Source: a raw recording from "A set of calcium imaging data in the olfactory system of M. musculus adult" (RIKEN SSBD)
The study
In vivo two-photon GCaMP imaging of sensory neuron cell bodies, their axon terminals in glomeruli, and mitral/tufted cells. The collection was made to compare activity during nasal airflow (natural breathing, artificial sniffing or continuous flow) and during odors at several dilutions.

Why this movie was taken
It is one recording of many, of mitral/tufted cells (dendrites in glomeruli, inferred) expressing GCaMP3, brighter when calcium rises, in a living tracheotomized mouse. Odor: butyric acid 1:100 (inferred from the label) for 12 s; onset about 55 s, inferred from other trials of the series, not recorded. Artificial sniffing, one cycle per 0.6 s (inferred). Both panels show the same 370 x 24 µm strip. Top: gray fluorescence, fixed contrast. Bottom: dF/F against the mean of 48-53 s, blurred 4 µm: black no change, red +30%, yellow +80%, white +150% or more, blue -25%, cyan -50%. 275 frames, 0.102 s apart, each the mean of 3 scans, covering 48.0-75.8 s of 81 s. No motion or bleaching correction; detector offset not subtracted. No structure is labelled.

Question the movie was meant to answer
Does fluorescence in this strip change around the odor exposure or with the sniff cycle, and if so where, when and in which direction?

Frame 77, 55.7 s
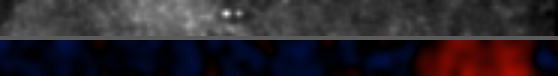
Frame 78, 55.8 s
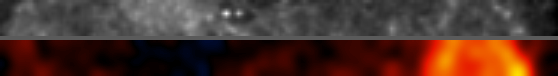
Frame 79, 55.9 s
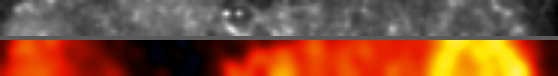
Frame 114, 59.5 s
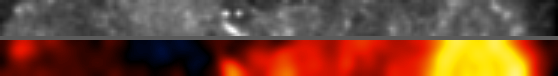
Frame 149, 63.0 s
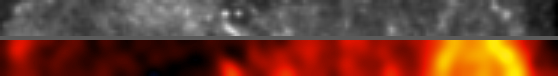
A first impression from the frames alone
Odor shifts the first compartment ahead in the sniff cycle, although clean air moves all regions together. At onset the first compartment is about 13% up at 55.7 s and 45% at 55.8 s, while the neighbour and opposite end reach 35-40% only at 55.9 s. The same one-frame lead recurs in each odor pulse, including 63.0-63.2, 63.6-63.7, 66.7-66.8 and 67.3-67.4 s. It also appears on the falling phase (66.9-67.0 s), so it is more than a larger signal crossing threshold sooner. The notes find no lead in the clean-air ripple before or after odor. Glomerulus-dependent onset latency is established. A lead that holds for 12 s of adaptation and vanishes with the odor suggests receptor-specific phase coding added to a shared airflow rhythm (inference). If the clean-air ripple is mostly tissue movement, its in-phase behaviour says nothing about neural timing.

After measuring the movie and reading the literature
Odor makes one glomerulus lead its neighbour
During butyric acid, one glomerulus-like patch of one mouse olfactory bulb field brightens almost 0.1 s before its neighbour on every artificial sniff measured (60 of 60, four trials), although the two pulse nearly together in clean air, which is the kind of odor-driven timing shift that the probable source study is known for.

What could not be tested comes first: there is no sniff trace, no unbinned scan, no second odor or dilution, and no image of the sensory input. Cause, receptor specificity and generality beyond this one field are therefore inference.

Mouse olfactory glomeruli each collect input from one receptor type, and mitral/tufted dendrites within them pulse with nasal airflow. The first reader saw one compartment run a frame ahead of other regions during butyric acid, but not in clean air.

Against its neighbour this is right. Responding regions pulse at about 1.66 Hz throughout. The compartment leads its neighbour by more than 40 ms in 60 of 60 odor cycles over four trials (median 97 ms), but in only 8 of 80 clean-air cycles. The delay map shows a step at the compartment border.

Against the opposite end it is only partly right. The lead is present in 60 of 60 odor cycles, but also in 9 of 40 clean cycles before and 20 of 40 after odor. Averaged over trials, the opposite end trails the neighbour by about 35 ms in clean air and the bright weak responder by 60-100 ms. Clean air does not move all regions together.

The lead is not a by-product of a larger signal. At the first odor sniff the compartment reaches a given fraction of its own peak about 0.1 s earlier; delay does not follow brightness within either region; pixels with matched pulse size still differ by almost 100 ms. In a simple model saturation makes the stronger region lag, although faster kinetics could add up to 22 ms of lead. Averaging three scans blurs all regions equally, and linearised gray, raw gray and colour readings agree. Sniff-locked lateral movement is about 0.1 um; depth movement is unmeasured.

Whether odor shifts the compartment's own rhythm is less secure. Its clean-air ripple is weak, may partly be neighbouring light, and its phase varies between clean segments. Its rise is advanced more than its fall (125 against 63 ms), as expected if a sensitive receptor crosses threshold earlier in each inhalation (inference).

The result is ordinary for this study. The record names no paper, but the design matches Iwata, Kiyonari and Imai 2017, on mechanosensory-based phase coding of odor identity, which I could not read. A later paper says it showed airflow-driven oscillations whose phase is shifted by odors. The nearest paper opened reports glomerulus-set latencies over about 150 ms. Observation confirmed for the neighbour; interpretation partly supported; novelty low.

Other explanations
1. Larger signal crossing threshold sooner. Against: delay is independent of amplitude inside A and inside N (quartile medians -77 to -81 and +19 to +20 ms); pixels matched for ripple dF/F 0.4-0.6 still differ, -77 (n=136) against +20 (n=71). Limit: tonic dF/F never overlaps in one bin with enough pixels; neighbouring bins give N +20 and A -59 (17 edge pixels). About 4%.
2. Saturating indicator. Against: in a simple model more gain makes the stronger region lag by 8-41 ms. For: halving decay time gave 2-22 ms lead at twice the gain, so kinetics could add some of the lead. Model only. About 6% as the whole cause.
3. Averaging, display or excerpting. Each frame averages 3 scans (102 ms, about a sixth of a cycle); this lowers and smears ripple equally in all regions and cannot give a lead between regions in odor only. Lead is the same from linearised gray, raw gray and the colour panel, within about 3 ms. The two pairs of trials sample different sniff-to-frame phases with the same result. About 1%.
4. Tissue movement. Sniff-locked lateral shift about 0.1 um; clean ripple has one sign at 99.8% of pixels. Depth movement is not measurable. About 2% for the odor lead, about 20% for a substantial part of the clean ripple.
5. A's clean ripple is out-of-focus light from neighbours. For: lower absolute amplitude in A, 0.0045 against 0.0077 in N, and in phase with N. Against: inside A the clean ripple map follows A's odor ripple map, r 0.69, but baseline also gives r 0.49; late after odor A's ripple rises above its pre-odor value in 3 of 4 trials (12, 11, 15), not in 14. About 40% as a major contributor; it weakens 'shift', not 'lead'.

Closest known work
Nearest paper opened: PMC6397951, Homma 2019 (passages): onset latency of odor calcium transients is set mainly by glomerulus, about 150 ms range overall, tens of ms within one. Same: size and glomerular border of the lead. Differs: juxtaglomerular cells, onset latency, no comparison with clean-air rhythm in the passages read.
Iwata et al. 2017 Neuron (NOT opened; known through PMC12506969, passages read): same preparation type and claim; specifics unknown.
PMC6597857, Short & Wachowiak 2019 (passages): artificial inhalation, two-photon calcium imaging, varied latencies in sensory input and mitral/tufted cells; 0.25 Hz inhalation in the passage read.
PMC7378796, 2020 (passages): sniff-locking; odor-evoked phase shift in putative mitral cells. Differs: cell-type focus.
PMC13116878 (passages): cites Iwata for airflow responses in about half of sensory-axon glomeruli and 80% for mitral dendrites.
PMC12236928 (abstract only): earliest glomeruli in a sniff represent odor identity.
Left as new: only the numbers for this field (lead over the neighbour about 97 ms, steady over 12 s); possibly already in the unread source.

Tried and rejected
Threshold or amplitude effect: normalised onsets, amplitude quartiles, matched pixels. Saturation: wrong sign in a model. Display or gamma: same lead in three signal readings. Lateral motion: about 0.1 um. Sensitivity of the clean-air test: leads of 0, 50, 95 and 150 ms written into the clean A trace were recovered (arithmetic check only); bootstrap 95% ranges for A leading N before odor all end below +16 ms. Repeated frames: consecutive main frames always differ. First-reader claim that all regions move together in clean air: not supported. Checks failed and were rerun.

